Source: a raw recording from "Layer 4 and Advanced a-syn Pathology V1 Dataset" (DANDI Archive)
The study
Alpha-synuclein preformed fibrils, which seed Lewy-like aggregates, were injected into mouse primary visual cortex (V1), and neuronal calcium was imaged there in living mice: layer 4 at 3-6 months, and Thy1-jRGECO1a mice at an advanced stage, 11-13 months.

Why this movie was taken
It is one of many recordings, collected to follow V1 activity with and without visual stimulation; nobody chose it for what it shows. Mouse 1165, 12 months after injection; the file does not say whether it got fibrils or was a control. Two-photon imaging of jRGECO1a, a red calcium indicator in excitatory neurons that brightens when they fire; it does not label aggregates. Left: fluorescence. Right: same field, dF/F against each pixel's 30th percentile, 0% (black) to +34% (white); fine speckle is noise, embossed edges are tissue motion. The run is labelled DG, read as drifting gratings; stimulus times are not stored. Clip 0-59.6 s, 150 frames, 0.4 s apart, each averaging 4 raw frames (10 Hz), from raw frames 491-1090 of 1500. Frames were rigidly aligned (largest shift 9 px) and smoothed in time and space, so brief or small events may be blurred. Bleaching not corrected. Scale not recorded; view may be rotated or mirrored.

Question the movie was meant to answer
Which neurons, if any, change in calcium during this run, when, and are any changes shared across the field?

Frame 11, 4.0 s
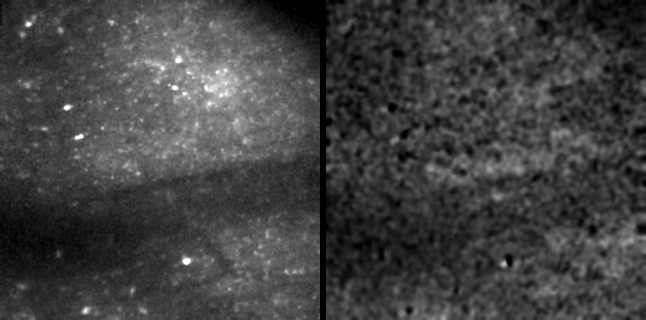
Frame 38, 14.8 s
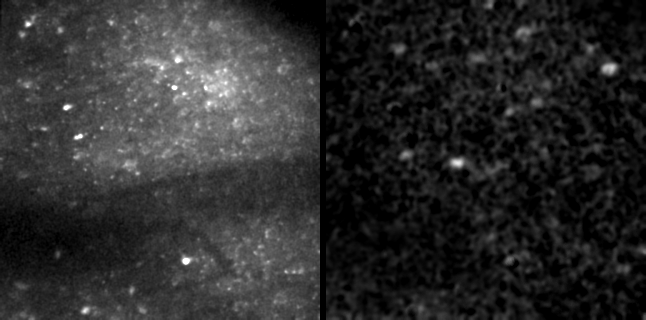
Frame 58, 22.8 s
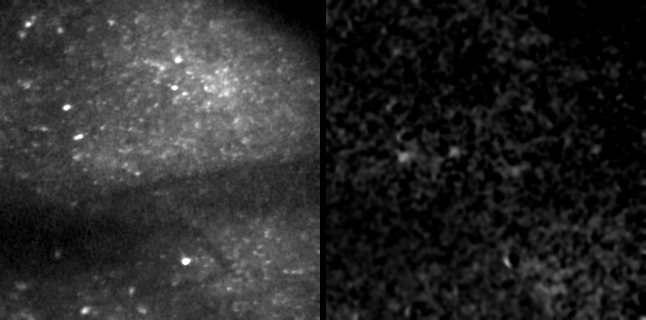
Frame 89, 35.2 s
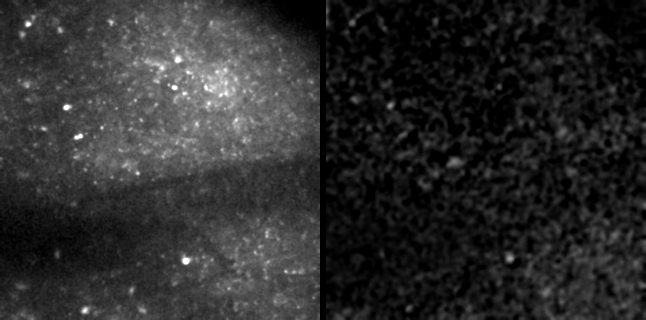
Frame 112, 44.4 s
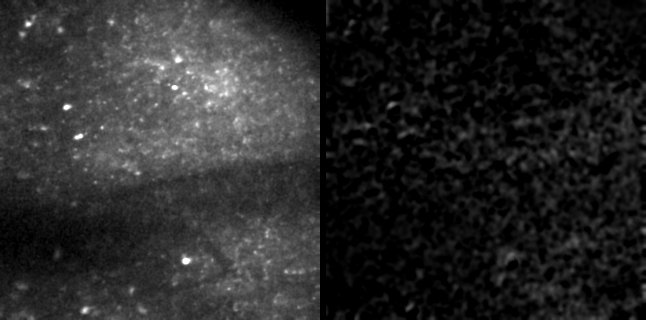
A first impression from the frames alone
Field-wide calcium surges every 4 s, likely stimulus-paced. The neuropil on both sides of the vessel shadow rises by roughly 8-15% near 3.6, 7.6, 11.2, 15.6 s and onward to 59.6 s, and the kymograph shows the bands. Detail stays crisp at several surges. The earlier comparison found the period in DG runs but not in the spontaneous runs examined. Repeated gratings are the likeliest driver, with arousal locked to the stimulus as an alternative. A robust neuropil rhythm with sparse, variable cell recruitment is a usable readout in this 12-month mouse, but treatment is unknown.

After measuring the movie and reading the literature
Visual cortex brightens every four seconds during gratings
In four of four runs labelled as showing drifting stripes, from three mice, the signal across the imaged patch of visual cortex rises and falls every four seconds, and in neither of two runs without stimulation, so it is most likely the ordinary response to a regularly repeated picture, although no stimulus record exists to prove it.

What could not be tested comes first: there is no stimulus log, no record of running or pupil, and no calcium-independent channel.

In this run from a 12-month mouse the whole imaged patch of visual cortex brightens and dims on a fixed four-second clock. Fourteen peaks are 3.6-4.4 s apart, a 4.00 s model explains 69% of the variance, and the mean swing is 10%. Tissue on both sides of the vessel shadow moves together. The first reader's description holds, though single peaks are about 6-13% and some are streaked.

The period appears in four of four grating-labelled runs from three mice and in neither of two spontaneous runs. A rhythm as large as mouse 1165's would have been detected in the spontaneous runs; one as weak as mouse 1166's would be borderline. Averaging four raw frames could not create it: signals that would alias to four seconds are cut to 10-12%, and the same processing gave no rhythm in spontaneous runs. The clip covers 60 of 150 s, so persistence through the run is unknown. A clock shared by three animals and seen only with stimulation points to the stimulus (inference).

Whether the rise is calcium is well supported in one mouse. In both runs of 1165 the rise is proportional to local brightness with almost no constant part, and bright puncta do not follow it, which rules out a gain change. In 1166 and 1167 these checks are weaker: about a third of the rise is independent of brightness, so some screen light is possible; fine detail itself cycles at four seconds; and the puncta test is inconclusive or scattered.

How the stimulus acts is open. In 1165 sharpness relative to brightness falls at peaks, but undivided detail does not cycle significantly, so most of that fall is haze. Yet larger surges carry more blur (r=0.61) and two of the largest are streaked. Evoked movement or arousal may add to the response. It is unlikely to be the whole effect: less-blurred cycles still rise about 8%, and a 4 s component survives regression on sharpness and shift in all four runs, though weakly in 1166 (p=0.03).

Reliable neuropil responses to gratings are published (PMC5519560), as are grating responses in this line (PMC6181368). The record reports no such result and no dataset paper was found. Mice differ in waveform, but treatment is unknown and nothing here ties that to synuclein. The finding is real, useful for recovering the missing stimulus period, and biologically ordinary.

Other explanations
1. Stimulus-evoked movement or arousal as main driver of the calcium rise in 1165 (about 20%; a contributor is likely). For: streaked frames 50 and 60, r=0.61 of surge size with blur. Against: 7.9% rise in less-blurred cycles, undivided detail without a 4 s cycle.
2. Axial movement imitating brightness (about 5% in 1165). Against: puncta do not follow, all tiles rise. Less well excluded in 1166 and 1167, where detail cycles at 4 s.
3. Screen light reaching the detector. In 1165 about 2% as main cause (intercept near zero). In 1166 and 1167 a contribution of up to about a third is not excluded. It would still be stimulus-paced.
4. Laser or gain cycling (about 1%). Excluded by puncta in 1165 and by absence in spontaneous runs.
5. Frame averaging or aliasing (about 1%). A 2.25 or 2.75 Hz signal would fold to 4 s at 2.5 frames/s, but four-frame averaging leaves only 10-12% of it, so a 10% swing would need a near-total raw modulation. The same pipeline gave no rhythm in spontaneous runs.
6. Spontaneous or pathological rhythm (about 1%): would not share 4.00 s across three mice.

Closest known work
PMC5519560 (nearest; passages read): two-photon imaging of mouse V1 with drifting gratings (600 ms) shows strong neuropil responses, more reliable than neighbouring cells; its stimulus-independent fluctuations are coherent to at least 200 um. Same: repeatable field-wide neuropil response. Differs: OGB/GCaMP6s, layer 2/3, no synuclein, known stimulus times. Left as new: only that a 4 s response is visible in these aged jRGECO1a mice and gives the missing stimulus period.
PMC6181368 (passages read): Thy1-jRGECO1a mice respond to gratings in V1; neuropil treated as contamination; no 12-month or fibril mice. Its note on lysosomal fluorescence may explain the steady puncta (inference).
PMC8643497 (passages read): calcium imaging in mice seeded with fibrils in the striatum, awake and anaesthetised; no grating-locked neuropil in the passages read.
PMC7318612 (abstract only): axial motion artefacts tied to behaviour.
PMC13251989 (abstract only): sensory stimuli also evoke movement and arousal.

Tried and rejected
Rejected as main cause in 1165: constant light, gain change, in-plane shift. Rejected for the pipeline: aliasing and averaging. Corrected on re-check: the sharpness dip was first read as mainly motion, but undivided detail shows no significant 4 s cycle in 1165; and the controls that pass in 1165 do not pass cleanly in 1166 and 1167. Common triggering from recording start: suggestive only. Cell recruitment was not quantified: low-blur events cluster at or just before the field peak in the main movie (28 and 21 in two of ten phase bins, 6-15 elsewhere), but the detector was loose, giving 299 sites in the 1235 run. 'Sparse, variable recruitment' is therefore untested.

